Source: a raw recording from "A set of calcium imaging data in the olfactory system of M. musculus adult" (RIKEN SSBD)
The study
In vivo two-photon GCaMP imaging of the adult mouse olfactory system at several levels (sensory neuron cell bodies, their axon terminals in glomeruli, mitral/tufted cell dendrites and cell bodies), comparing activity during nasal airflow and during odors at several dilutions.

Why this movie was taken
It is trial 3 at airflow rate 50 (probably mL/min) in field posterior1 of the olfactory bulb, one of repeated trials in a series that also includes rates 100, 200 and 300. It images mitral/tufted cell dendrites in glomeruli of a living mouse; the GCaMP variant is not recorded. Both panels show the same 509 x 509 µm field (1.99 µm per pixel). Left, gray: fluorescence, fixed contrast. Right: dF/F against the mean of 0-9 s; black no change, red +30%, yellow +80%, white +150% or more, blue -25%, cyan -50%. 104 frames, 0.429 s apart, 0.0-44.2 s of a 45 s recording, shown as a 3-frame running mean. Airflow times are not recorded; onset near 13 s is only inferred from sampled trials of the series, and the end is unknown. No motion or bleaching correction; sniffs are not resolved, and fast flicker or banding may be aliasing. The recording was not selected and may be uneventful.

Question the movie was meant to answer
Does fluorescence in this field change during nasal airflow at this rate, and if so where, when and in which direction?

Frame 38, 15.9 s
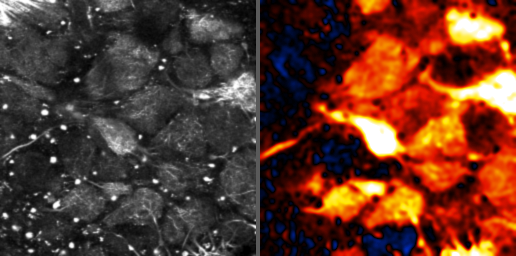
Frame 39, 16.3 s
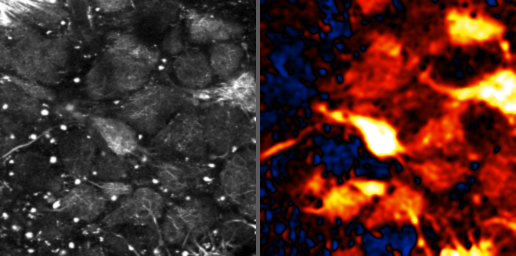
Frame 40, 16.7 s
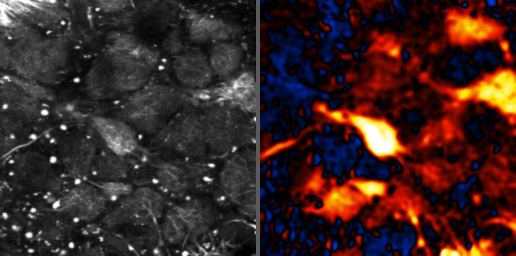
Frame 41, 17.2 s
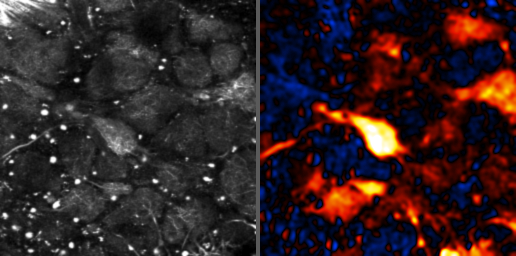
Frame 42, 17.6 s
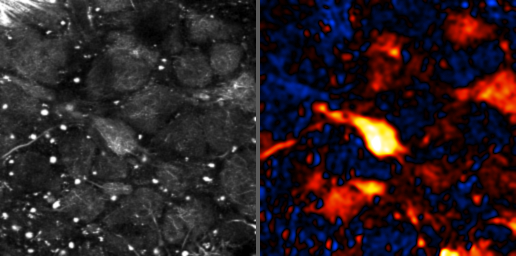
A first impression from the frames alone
A spontaneously active glomerulus is silent or suppressed during the evoked response. This territory shows weak glomerulus-sized rises at 0.0 s and again at about 31-34, 37-38 and 43-44 s, so its tufts are labelled, in focus and excitable. It does not join the 13.3 s response and is below its mean around 15.9-17.6 s, although scattered light from bright neighbours should push it upward. Established knowledge: periglomerular and short-axon circuits can inhibit neighbouring tufts and sensory terminals. Inference: airflow suppresses its ongoing drive. The dip is only a few percent and coincides with a small sideways shift.

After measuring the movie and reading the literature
Airflow dims one glomerulus; it later brightens
In 6 of 6 trials from one field of a mouse's olfactory bulb, the output-neuron dendrites of one glomerulus dimmed for a few seconds after most of their neighbours lit up in response to nasal airflow, slightly at the lowest flow and strongly in the single high-flow trial, and were brighter than at rest later on.

In this field nasal airflow excites most glomeruli, yet one tuft below and left of the elongated responder does the opposite. What could not be tested comes first: there is no no-flow movie, no receptor block, no image of sensory input, and only one opened trial each at 100 and 300. Cause, and dependence on flow rate, therefore remain open.

The first reader suspected a few-percent dip, possibly due to movement. The dip is real. In 6 of 6 movies the glomerulus at 16.3-18.5 s is below every comparable pre-onset window, on both panels and with every ROI placement tried. It survives registration, the seams around it brighten by 30-43%, and nearby bright spots change by less than 3% on average. On the panel that keeps the detector offset the dip is about half as large: 2-4% at 50 and 100, 14% at 300.

The claim must stay narrow. At 50 the dip outlasts 19 s in only 2 of 4 trials. At 100 it is no deeper than at 50, but lasts. At 300, in 1 of 1 movie, the glomerulus begins to dim as its neighbours light up, stays 22-29% down until about 23.6 s, then climbs to as much as 44% above rest. Nor is it alone: mapped at -10% it stands out in 2 of 6 movies, whereas a territory at upper left does so in 6 of 6; one false territory appeared in a pre-onset control map.

The reader's 'spontaneous' rises need correcting. The one at 0.0 s is an ordinary fluctuation. The later ones sit on a level raised above the pre-onset range in 6 of 6 movies, highest at 300. The glomerulus is livelier than most patches before onset (82nd-100th percentile), so it may have activity to lose.

Suppression of ongoing activity during the response is thus supported; inhibition by neighbours is only one candidate. Loss of excitatory drive fits equally well, and at 50 an undershoot after weak hidden excitation remains fair. Blood-volume darkening was not measured directly; steady bright spots at the glomerulus's edge argue against it at 300, less so at 50.

The nearest opened paper, PMC11908152, reports odor suppression of mitral/tufted glomeruli that grows with concentration and with excitation nearby. Another ties such suppression to reduced glutamate input (PMC8059884). What is left is airflow as the stimulus and the raised level afterwards, in one glomerulus. The record has no paper; the probable source, Iwata et al. 2017, and Wu et al. 2017 could not be read and may show it. I score this as a new case of a known kind.

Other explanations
1. Motion or focus (about 4%). For: a 0.4 px shift coincides; contrast index -3 to -9%. Against: dip survives registration and 18 of 18 ROI placements in 6 of 6 movies; the shift persists after 28 s while the ROI is bright; the 300 dip is larger with a similar shift (0.35 px).

2. Bleaching, gain or clipping (about 1%). Against: recovery and overshoot; seams rise; no clipped pixels.

3. Undershoot or adaptation after a weak hidden excitation (about 20% at rate 50; about 5% at 300). For: +1 to +7% comes first at 50; excited neighbours such as (192,70) also undershoot by 5-13% after +25 to +35%. Against: the first phase is no more than haze would give, and at 300 there is none.

4. Baseline inflated by spontaneous activity (about 3%). Against: with a 9.4-12.4 s baseline the dips at 50 are -9.4, -6.3, -4.1, -3.8%.

5. Blood-volume darkening (about 4%). For: slow; not measured directly. Against: six bright puncta at the ROI edge have a median change of -0.1% at 300 while the ROI falls 24%, whereas absorption above the plane should dim both. Against that test: one punctum fell 17%, and medians at 50 range -3.8 to +0.7%, so for the small dips at 50 it is weaker.

6. Less excitatory input rather than lateral inhibition (about 40% as mechanism): favoured for odor suppression by PMC8059884; dendritic GCaMP alone cannot separate these.

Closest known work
NEAREST OPENED: PMC11908152, two-photon imaging of mitral/tufted glomeruli in awake mice: 14% of categorised glomeruli were only suppressed, more at higher odor concentration, and suppression scaled with excitation in the same field. Same: suppressed tufts among excited ones. Differs: odor, with clean air always flowing. Left as new: the stimulus is airflow without a listed odor, and the level afterwards is above rest, in one glomerulus of one field (6 of 6 movies).

PMC8059884 (opened): suppressive mitral/tufted calcium responses nearly always came with lower glutamate input. Differs: odors.

PMC3027679 (opened): rat mitral/tufted units at several flow rates of deodorized and odorized air, with suppressive respiration-locked patterns. Differs: units, respiration-locked patterns rather than a sustained glomerular decrease. It narrows the novelty of flow-related suppression.

PMC13116878 (opened): stable basal glomerular activity partly driven by airflow. Differs: no airflow-evoked suppression in passages read.

PMC12506969 (opened): airflow discrimination and the bulb inhibitory network. Differs: no suppressed mitral/tufted glomerulus in passages read.

PMC6596515 (Wu et al. 2017): tried, not open. It and Iwata 2017 are the likeliest prior reports. PMC6367436 (abstract only): sparse lateral inhibition.

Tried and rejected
Motion, gain, bleaching and clipping as the cause. Duplicate frames: none. Baseline choice: dip survives.

Projection, averaging, excerpting: each movie is a single scanned plane, not a depth projection; out-of-plane haze adds positive signal and cannot make the dip. The 3-frame running mean blurs onsets by about one frame and makes neighbouring frames dependent (hence window, not frame, tests); it cannot make a dip lasting 2-10 s. Black-level subtraction roughly doubles left-panel size but not sign. ROI chosen from the main movie's late frames: favours late brightening there only. The three-trial listing at 200 was not opened (session limit of 5 movies).

'Dip larger in trials with higher activity just before onset': pre-onset 2.1, 3.0, -1.2, -3.9, 1.5, 2.0% against dips -8.1, -4.1, -4.8, -6.9, -7.7, -24.3% (50_3, 50_4, 50_2, 50_1, 100_1, 300_4); no visible relation, n = 6. A seam-subtracted trace gives deeper dips (-14 to -34%) but the 0.7 weight is arbitrary; not used. Failed scripts: a check (replaced by 9) and the last block of a check (redone in 28).

